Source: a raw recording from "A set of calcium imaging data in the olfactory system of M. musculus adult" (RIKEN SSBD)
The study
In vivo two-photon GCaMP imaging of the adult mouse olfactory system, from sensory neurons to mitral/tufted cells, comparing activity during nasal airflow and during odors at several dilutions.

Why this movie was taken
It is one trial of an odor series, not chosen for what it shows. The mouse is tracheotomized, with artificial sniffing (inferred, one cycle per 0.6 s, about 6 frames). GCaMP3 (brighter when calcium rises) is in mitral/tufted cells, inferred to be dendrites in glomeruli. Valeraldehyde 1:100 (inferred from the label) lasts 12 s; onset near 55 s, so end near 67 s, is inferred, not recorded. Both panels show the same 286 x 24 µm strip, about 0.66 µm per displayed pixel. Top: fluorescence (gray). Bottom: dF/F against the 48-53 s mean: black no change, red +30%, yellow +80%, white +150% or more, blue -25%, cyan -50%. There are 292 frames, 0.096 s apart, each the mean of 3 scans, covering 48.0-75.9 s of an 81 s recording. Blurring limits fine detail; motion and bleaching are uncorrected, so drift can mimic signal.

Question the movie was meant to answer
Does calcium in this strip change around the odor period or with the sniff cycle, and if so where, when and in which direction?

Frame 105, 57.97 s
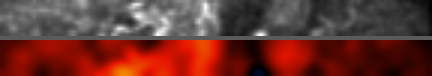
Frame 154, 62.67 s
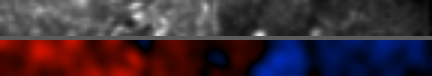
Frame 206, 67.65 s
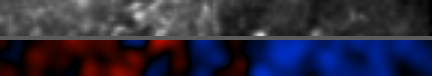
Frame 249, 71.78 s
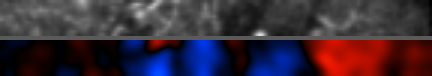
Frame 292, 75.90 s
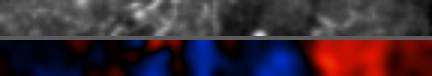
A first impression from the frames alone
Suppressed dendrites rebound with sniff-locked waves after the inferred odor end. Seen: calcium in this tissue lies 10 to 15% below its mean until about 67.65 s and returns to baseline or just above by 67.85 s. It then pulses once per 0.6 s sniff, growing over several sniffs to about +50%. Troughs stay above baseline, and the pulses last to the clip's end, against 4 to 5% before odor. Known: off-responses and sensory adaptation exist in the olfactory system. Inference: three mechanisms fit. Sensory axons silenced by a high dose (depolarization block or adaptation) may fire again as odor thins through their working range. Inhibition may lift. Or the airflow response may have gained strength after odor. Growth over several sniffs argues against a single off-burst. The summary says three sister trials repeat the sequence.

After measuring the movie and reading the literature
Quieted smell-bulb dendrites pulse again after odor ends
In one strip of mouse olfactory bulb, in 4 of 4 trials, one area of dendrites responds strongly to valeraldehyde, sinks below its starting level, and then, about when the odor should stop, begins to pulse with each artificial sniff; the cause is untested, and leftover odor is the likeliest.

The cause could not be tested: there is no odor record, clean-air trial, weaker dose, sensory-terminal movie or sniff trace. What is secure is the event itself, seen in 4 of 4 trials of valeraldehyde 1:100 in one strip. These trials are not independent animals.

At odor onset the right-hand dendrites brighten strongly, 0.2-0.3 s before the left regions. Over about five seconds their sniff pulses fade and their mean sinks 10 to 14% below baseline, while the left keeps pulsing every 0.6 s. About when the odor should end, the right area wakes. The first small pulse comes 12.75 s after onset in every trial, although onset varies by 0.4 s. Pulses grow over several sniffs to 51-67%, then shrink to 33-51% by the clip's end. Before odor they were only 6 to 8%. The first reader was right, with small corrections to the baseline size, the first trough and the late decline.

Averaging, blur or motion did not make this train. The gray panel shows it, the map matches the onset map, sniff-locked shifts are at most 0.19 µm, and synthetic pulses through the same averaging return the correct phase. The suppression is less clean: slow shifts up to 1 µm coincide with it and focus is unmeasured.

Timing within the sniff gives one robust clue. The rebound comes earlier than the pre-odor rhythm in 4 of 4 trials at every plausible clock. This speaks against a simple gain in the airflow response, though a stronger drive could also shorten latency. A second clue, a slide back toward the airflow phase, holds if the clock stays at the 0.600 s measured during odor and disappears at 0.604 s. I therefore lowered my confidence.

My reading, at about 50%, is that leftover odor re-drives a sensitive glomerulus that the full dose had quieted. Against it, the middle patch responded more strongly and as early but does not rebound in 4 of 4, and the left shows no clear sniff-locked tail. Airflow gain and release from inhibition remain live, at about 18% each. Whether the quieting arises in sensory neurons or in the bulb is unknown.

The nearest paper I opened attributes small post-odor transients in a similar mouse preparation to incomplete clearance. Offset firing after inhibition is known in locust receptor neurons, and OFF cells in mouse bulb. What is left as new is a large, growing, phase-advanced train confined to one area. The source paper was not found and may plot it. I score it as a new case of a known kind.

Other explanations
1. Strengthened airflow response after odor, about 18%. For: sniff-locked, persists to clip end. Against: 33-37% pulses against 6-8% before, and an earlier phase in 4 of 4, which a pure gain change would not give. A larger drive could shorten latency, so not excluded.

2. Release from inhibition, or rebound excitation in the bulb without odor, about 18%. For: suppression precedes it in 4 of 4; mid-left tissue falls to -4 to -8% as the right rises in 4 of 4. Against: growth over several sniffs and a duration over 7 s; suppression deepens while left activity is falling; the equally suppressed patch stays down.

3. Odor delivery (valve, flow change, odor re-entering the line), about 10%. For: identical 12.75 s timing. Against: left pulses stop and one area responds. No flow record; it overlaps with leftover odor.

4. Motion, focus, bleaching or decoding as the source of the rebound, under 2%. Against: small sniff-locked shifts, gray panel agrees, map equals onset map, 4 of 4. It could contribute to the 10-14% suppression, which coincides with the largest slow shifts.

5. Not decided between these: a few percent.

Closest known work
Nearest: PMC6597857 (passages opened). Mouse bulb, artificial inhalation, two-photon calcium; small transients just after odor are attributed to incomplete odor clearance. Left as new: a large train that grows over several sniffs after suppression, confined to one area, earlier in the sniff than the pre-odor rhythm.

PMC9925048 (passages opened): locust receptor neurons with an "offset" motif, inhibited during odor and above baseline after, growing with repeated pulses. Differs: insect, receptor neurons, no sniffing.

PMC3578271 (passages opened): mouse juxtaglomerular cells with transient OFF responses that follow odor duration. Differs: interneuron somata, no sniff train in the passages.

PMC8059884 (passages opened): mitral/tufted suppression nearly always accompanied by suppressed glutamate input. Bears on the quieting only.

PMC6397952 (passages opened): some mitral/tufted cells respond to concentration decrements. Differs: spikes, awake mice.

PMC3610170 (passages opened): apparent offset responses from sniff bursts; excluded if artificial sniffing is constant.

PMC11908152, PMC8127944 (passages opened): no matching result in the passages; the latter cites rebound excitation in tufted cells.

PMC5719977 (not opened, abstract opening only): mitral cells adapt to continuous background odor.

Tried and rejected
Tests against my own reading:
- Sniff clock. Left and mid-left pulses during odor give 0.5998 and 0.6006 s (intervals 0.5986-0.6013). The right area before odor gives 0.603 (0.600-0.606) and the rebound 0.6046 (0.6037-0.6055). The patch after odor gives 0.599 (0.596-0.602), but its pulses are weak and may include light from the neighbor. So the lead over the pre-odor rhythm survives (mean 0.10 to 0.35 cycle for clocks 0.599-0.604), whereas the drift falls from 0.07 to 0.005, and the lag behind the odor response changes from +0.11 to -0.06. A slowed sniff machine is not excluded.
- Averaging: each frame is 3 scans, 0.16 of a cycle. Synthetic growing pulses put through this averaging and the same fit give phase bias under 0.001 and scatter under 0.006 cycle. Averaging and the 4 µm blur do not create the lead or the train; the blur can spread signal into patch and gap. The clip stops at 75.9 s, so the tail is cut off.
- Gap stability: decoded dF/F stays within 7% from 60 s on, but the gray gap reads 11-20% above baseline late in odor, probably inflated by display contrast. My first statement that it was stable within 5% was too strong. It moves opposite to the right area's suppression.
- Motion: slow shifts of 0.5-1.0 µm coincide with the suppression; the rebound occurs with smaller shifts.
- Left offset: in trial 17 weak left bumps continue to 68.4 and 69.2 s, so the left does not stop cleanly in every trial.
- Phase set only by pulse size: at comparable sizes (about 22% in odor, 25-35% in rebound) phases differ at a 0.600 s clock; clock-dependent.
- Lateral inhibition from visible left regions: wrong time course.
- Noise: control periods 3.6% or less against 33-37%.

